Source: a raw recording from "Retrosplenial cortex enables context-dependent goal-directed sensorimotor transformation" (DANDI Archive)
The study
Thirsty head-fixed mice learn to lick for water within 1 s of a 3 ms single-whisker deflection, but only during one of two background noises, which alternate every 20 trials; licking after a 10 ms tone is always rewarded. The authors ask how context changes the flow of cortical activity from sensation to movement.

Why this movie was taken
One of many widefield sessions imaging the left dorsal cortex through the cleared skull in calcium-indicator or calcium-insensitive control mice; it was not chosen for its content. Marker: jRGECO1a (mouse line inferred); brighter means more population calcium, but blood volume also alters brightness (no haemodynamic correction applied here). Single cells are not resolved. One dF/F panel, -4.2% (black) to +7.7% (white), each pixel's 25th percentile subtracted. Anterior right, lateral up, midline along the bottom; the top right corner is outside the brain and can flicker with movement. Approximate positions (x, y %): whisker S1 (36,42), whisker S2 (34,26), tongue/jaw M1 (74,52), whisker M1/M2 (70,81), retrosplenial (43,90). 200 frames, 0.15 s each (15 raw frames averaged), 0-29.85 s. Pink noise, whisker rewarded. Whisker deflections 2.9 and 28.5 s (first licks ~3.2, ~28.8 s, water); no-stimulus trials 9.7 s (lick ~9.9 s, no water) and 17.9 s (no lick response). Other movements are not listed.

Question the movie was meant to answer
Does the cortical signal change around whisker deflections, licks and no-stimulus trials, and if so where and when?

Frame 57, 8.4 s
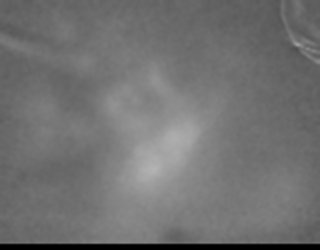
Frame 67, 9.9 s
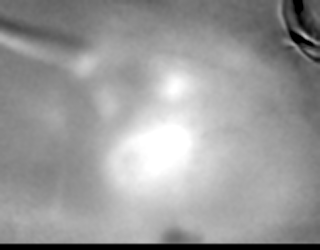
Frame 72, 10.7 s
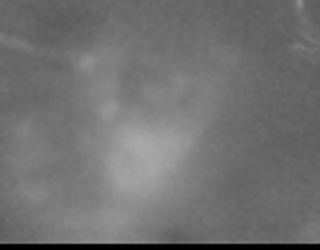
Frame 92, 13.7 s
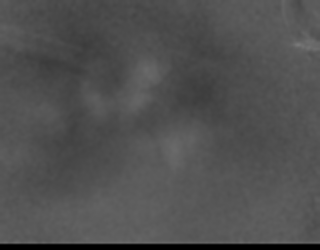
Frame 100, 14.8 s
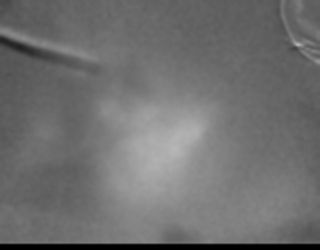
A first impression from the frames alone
Posterior cortex switches between bright and silent as one sharply bounded territory, sometimes in alternate frames. Seen: a posterior territory with a blunt anterior tip and an abrupt medial edge is bright at 16.2 s and well below baseline at 21.3 and 28.1 s, with much the same outline both times. At 5.3–5.6 s it rises, falls and rises in successive 0.15 s frames. Known: calcium populations can show up/down states, and visual and retrosplenial cortex share bouts near 5 Hz in awake mice (PMC12894671). Inference: a whole area is gated on and off up to its border, which a passing wave or blood volume would not easily produce. The alternate-frame swings may be an undersampled faster rhythm. One-frame falls of about 4% are steep for jRGECO1a, so an optical part is possible.

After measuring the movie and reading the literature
Likely visual cortex brightens and darkens together
In three awake mice the calcium signal over what is probably visual cortex repeatedly rose and fell together within about 0.15 s, inside a similar outline each time, but in graded and often partial fashion rather than as an on/off switch, and one calcium-insensitive control mouse did not show it.

What could not be tested comes first: the area is called visual cortex from position only, no unaveraged spectrum was available, and no pupil, LFP or reflectance exists here. Two claims of the finding failed. The territory does not switch between two states: its level is unimodal in 5 of 5 jRGECO1a movies. Nor does it usually change as a whole: 16 of 54 dark events and 17 of 39 bright events reach 90% of its pixels, 2 of 12 and 2 of 7 in the main movie.

What survives is a co-varying territory. Frames 36-38 read +1.6, -2.3 and +1.3%, and frame 137 to 138 falls from +2.7 to -1.4%. In all 19 steps above 1.5% at least 94% of pixels move the same way. Mapping which pixels change together gives a similar outline in 5 of 5 jRGECO1a movies from three mice (IoU 0.77-0.94 with the main one), and the outline holds when the seed moves (0.70-0.95). In the one tdTomato movie it follows the seed (down to 0.31). Steps above 2% number 6-30 against zero. Image motion predicts them weakly. So calcium is likely, on one control.

The outline is not fixed: averaged bright and dark masks overlap by 0.54 in the main movie, and single pairs range from 0.76 to 0.41. Other areas step as strongly. Of 54 dark events 43 are confined, but frames 173-177 involve much of the hemisphere. Retrosplenial cortex at the given position does not share the residual signal (-0.04).

Could processing have made it? Averaging 15 raw frames hides anything above 3.33 Hz and can turn faster activity into alternate-frame swings, but cannot make a border. The percentile baseline makes 'below baseline' arbitrary, so silence is not shown. Display clipping flattened some dark frames; the border remains without them. Median removal biases correlations with distant areas. The clip is one 30 s excerpt per session.

A rhythm is not shown: reversals never exceeded surrogates. Fast swings grew at low level in two of five movies and shrank in one.

The best reading is ordinary graded low-frequency activity. Nearest is PMC7758730, with 3-6 Hz widefield calcium fluctuations in task mice; PMC12894671 shows 5-Hz bouts in V1 and retrosplenial cortex. The source passages searched do not describe this. Only the single-event outlines are left as new, and they are descriptive.

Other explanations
1. Optical, blood or movement artefact: 5%. Against: tdTomato one-frame change SD 0.26%, largest fall 0.95%, versus 0.9-1.6% and 2.7-5.2%; its seed mask follows the seed. For: n = 1 control mouse and clip, line inferred, no haemodynamic correction; slow offsets may include blood.
2. Global state change most visible in visual cortex: 15%. For: raw one-frame changes correlate 0.48 with whisker S1 and 0.46 with RSC; 11 of 54 dark events are not confined; frames 173-177 near-hemispheric. Against: 43 of 54 dark and 39 of 39 bright events confined.
3. All-or-none area gating: about 3%. For: at least 94% same sign at all 19 large steps. Against: unimodal in 5 of 5, whole in 16 of 54 dark events, partial fills at frames 139-144.
4. Epileptiform activity of an indicator line: about 2%, untested electrically. Large rises exist and speak slightly for it (ROI rises of 5.95% in the second PB175 movie and 6.46% in PB186).
5. Indicator too slow: not a strong objection. A 4.1% fall needs 8-18% activity-dependent fluorescence for assumed decay constants of 0.2-0.6 s.

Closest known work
PMC7758730 (Jacobs et al. 2020, passages opened), nearest: widefield GCaMP in task mice; 3-6 Hz fluctuations, reported in visual cortex and elsewhere, larger before Misses; V1 widefield signal coherent with local spiking, muscimol reduces 3-6 Hz power to 18.7%. Same: low-frequency widefield calcium fluctuation in task mice. Differs: band power called predominantly global; no single-event outlines. Left as new: single-event outlines, with a seed-independent border in 5 movies from 3 mice; descriptive only.
PMC12894671 (White et al. 2026, passages opened): voltage imaging in awake mice; spontaneous and evoked 5-Hz bouts in V1, with co-occurring bouts in RSC. Same: bouts in visual cortex. Differs: voltage; the pairing with RSC is not seen at the RSC position here.
PMC8018737 (Gao et al. 2021, passages opened): familiarity-evoked 5-Hz V1 oscillation; cites spontaneous 3-5 Hz V1 oscillations and quiet-wake low-frequency fluctuation. Not imaging of areas.
PMC5550430 (not opened; abstract): standing waves in V1 in induced seizures.
PMC10015011 (not opened; abstract): local wave events in wake voltage imaging.
PMC5444194 and PMC8815448 were not available.

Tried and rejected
Two-state switching: unimodal levels in 5 of 5. Whole-territory events as the rule: 16 of 54 dark, 17 of 39 bright. Rim-first spread as a rule: in a few main-movie episodes, not in onset averages, where the core is darkest. Rhythm beyond the signal's own spectrum: no. Burst clustering: p < 0.001 in all six movies including tdTomato, so uninformative. Movement: r = 0.15. Visual-retrosplenial unit: not at the given RSC position. Negative residual correlations with motor areas (-0.24 to -0.47) are not interpreted, because median removal forces some. Could not be run: unaveraged spectrum, retinotopy or atlas overlay, pupil, LFP, reflectance.

